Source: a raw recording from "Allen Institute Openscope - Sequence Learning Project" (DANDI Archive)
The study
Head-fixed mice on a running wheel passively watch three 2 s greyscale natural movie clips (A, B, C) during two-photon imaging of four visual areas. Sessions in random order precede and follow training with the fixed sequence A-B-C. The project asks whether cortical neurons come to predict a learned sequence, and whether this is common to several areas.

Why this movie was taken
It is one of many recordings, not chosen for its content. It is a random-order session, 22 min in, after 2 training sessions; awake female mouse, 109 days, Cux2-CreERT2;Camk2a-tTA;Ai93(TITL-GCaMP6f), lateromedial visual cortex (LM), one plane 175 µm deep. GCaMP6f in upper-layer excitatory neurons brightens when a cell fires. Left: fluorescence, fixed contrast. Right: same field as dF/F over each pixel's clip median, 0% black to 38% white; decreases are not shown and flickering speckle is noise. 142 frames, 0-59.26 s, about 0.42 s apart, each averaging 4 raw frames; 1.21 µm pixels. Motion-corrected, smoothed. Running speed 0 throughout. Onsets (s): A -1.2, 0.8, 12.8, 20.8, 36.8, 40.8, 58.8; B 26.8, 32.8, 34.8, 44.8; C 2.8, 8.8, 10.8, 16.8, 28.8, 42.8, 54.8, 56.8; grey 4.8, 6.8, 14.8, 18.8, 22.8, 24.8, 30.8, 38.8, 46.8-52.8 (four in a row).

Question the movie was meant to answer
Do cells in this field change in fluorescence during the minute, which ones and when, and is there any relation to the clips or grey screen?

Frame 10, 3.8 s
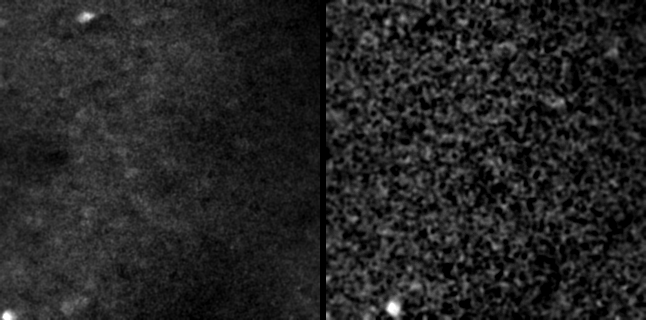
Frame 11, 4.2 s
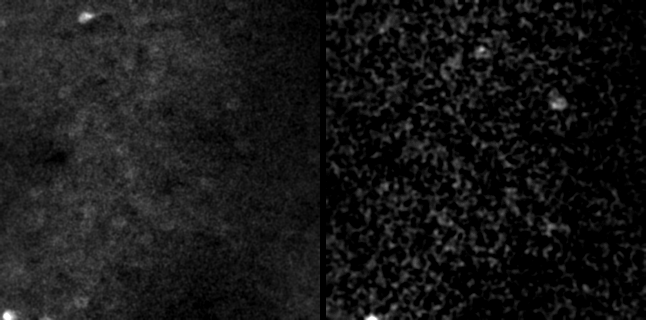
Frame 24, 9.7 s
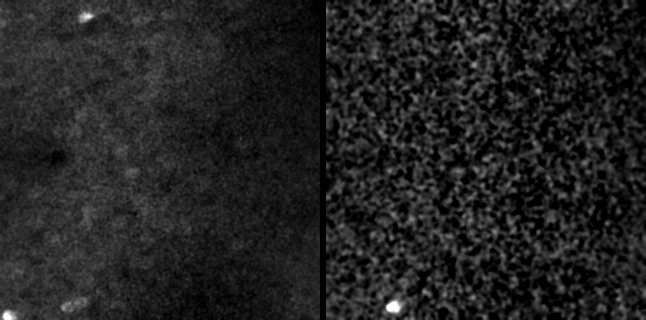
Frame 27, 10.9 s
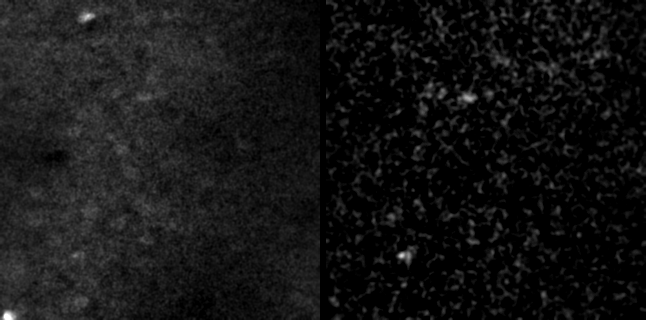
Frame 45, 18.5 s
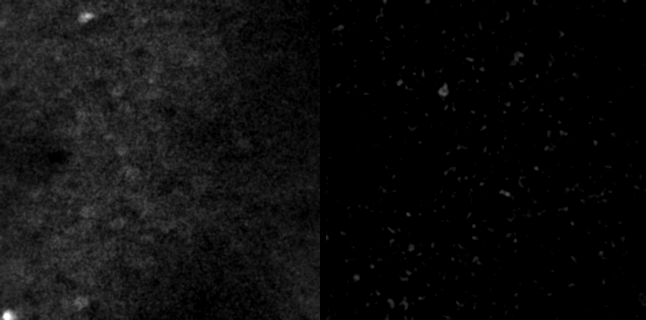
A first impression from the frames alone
A possible clip-to-A transition cell, with the last A perhaps adding a fourth case. My notes have a lower-left cell firing as A begins at 0.8, 13.0 and 37.0 s, each time after another clip, and not at 20.8 or 40.8 s, after grey. At 58.8 s, as A follows C, the right-hand member of the lower-left pair lies within roughly one soma width of the 37.0 s cell and may be the same neuron. If so, it fires in all four As that follow a clip and in neither that follows grey. The preceding clips were A, C, B and C, so the pattern does not favour the trained C-to-A order alone. Sensitivity to the image change, or contrast adaptation during clips, is a simpler inference than sequence coding. Identity at 58.8 s is uncertain, and late input from the preceding clip is possible because of the short delay.

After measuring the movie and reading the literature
A sparse neuron answering only clip A
One mouse visual-cortex cell flashed at the start of one film clip in 3 of 6 showings in a minute and at nothing else, but the supposed fourth flash came from a neighbouring cell, and silence after two blank screens is too few trials to show that the preceding picture matters.

The test this claim needs, A responses of one cell sorted by predecessor over a whole session, cannot be run on a one-minute excerpt. What can be counted is 3 of 4 As after a clip and 0 of 2 after grey, a split with probability 0.20.

Three of the four claimed events are real. A small upper-layer source in the lower left of this LM field lights up at 0.84-1.26, 13.03 and 36.98-37.41 s, at 7-11 times local noise at its main frames, within the first two sampled frames of clip A. The same pixels are active each time (r 0.74-0.90), frame motion is 0.3 px or less, and no other independent event appears at the site. The three As followed A, C and B.

The fourth event is another cell: 11 um away, broader, and uncorrelated in pattern with the first. The signal left at the first cell's site is no larger than the neighbour's halo in other directions. A later response there would have been cut off by the end of the clip.

The same field was imaged on two later days. The mapped site responds clearly at 1 of 10 As in the training movie, all after C, and at none of 7 in the random session. Its A preference there is weak: about 3% of random sites do as well. If it is the same cell in the same focus, which is inferred, two misses after grey need no special reason. Pooled, 4 of 20 after clips against 0 of 3 after grey gives p = 0.55.

Some measurements go against this reading. Two other A-cells in this field were weaker after grey. Over the five movies with both kinds of trial, four had more A-responding sites after clips (p = 0.064), though B and C showed no such lean and this field alone gave p = 0.50. Four sites here responded best to a grey-preceded A. Cell-specific adaptation thus remains possible; learned C-to-A coding is disfavoured.

Processing could not have made the repeating footprint: it is present in the fluorescence panel, not only in dF/F. The 0.42 s averaging blurs latency, and the excerpt limits trials. The median baseline does not favour any stimulus. 

The best reading is an ordinary sparse, variable clip-selective neuron, as described for natural movies in mouse V1 (PMC8397750). The cause of its silence after grey is untested, and the claim covers one cell. No source paper was found.

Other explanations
1. The preceding stimulus gates this cell's A response (contrast or luminance adaptation, image-change sensitivity): about 22%. For: 3 of 4 against 0 of 2; cells (154,127) and (262,86) lean the same way; 4 of 5 movies lean this way for A (p 0.064). Against: p = 0.20 in this cell; A after A evoked a response, which simple image-change sensitivity would not favour; B and C show no such lean (2 of 5 movies each); in this field 2, 4 and 5 sites responded to A after clips and 4 and 2 after grey (permutation p 0.50), and (115,224), (78,22), (71,213) and (10,263) responded best to a grey-preceded A.
2. Learned C-to-A coding: about 2%. Predecessors were A, C and B; the second C-to-A (58.8 s) gave no cell-specific signal; only 1-2 of 10 C-to-A transitions worked in the training movie.
3. Late response to the end of the preceding clip: about 4%. Three different predecessors argue against it; time averaging over 0.42 s and the unknown timestamp convention (start or centre of the average) leave about 0.2 s uncertainty.
4. Artefact (motion, light leak, cross-talk from another imaging plane): about 2%. Motion is small and the footprint is a repeating single soma-sized source. Cross-talk could misplace the cell in depth; it cannot be tested in one plane.

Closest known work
PMC8397750 (passages opened), nearest: mouse V1 neurons answer repeated natural movie clips in brief episodes, precise in time but unstable in gain across weeks. Same: brief, time-locked, variable clip response. Differs: V1, one repeated movie, no sorting by predecessor. Left as new: only the untested clip-versus-grey dependence in LM.
PMC10849505 (passages opened): V1 layer 2/3 sequence training; after training more cells peak near element onset or just before the next transition; the sequence an A came from could be decoded. Differs: gratings of 250 ms, V1, cells not tracked across days.
PMC5298877 (passages opened): contrast adaptation in mouse V1 depends on stimulus relevance, and activity is kept or raised in awake naive mice. Bears on the adaptation rival; gratings of several seconds.
PMC7018721 (not opened; abstract opening): sparse, trial-variable V1 responses to natural images.
PMC3789212 (not opened; abstract opening): specificity of contrast adaptation in mouse V1.

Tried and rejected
Frame 141 as the same cell: rejected. Frame motion: rejected. First centroid attempt used a wrong vertical offset and was discarded. A firm repeat of A-locking on later days: downgraded, because several positions were tried, p values were uncorrected (0.014-0.042), and about 3% of random sites pass. Cross-day identity: fields register well (r 0.81 and 0.90), but in the later session the local peak is 3 px off in both directions and weak, and in the training movie the image peak (+1, +2 px) and the best trace position (-3 px in x) disagree. A population-wide loss of A responses after grey: absent in this field (p 0.50), suggestive over five movies (p 0.064), not shown for B or C.

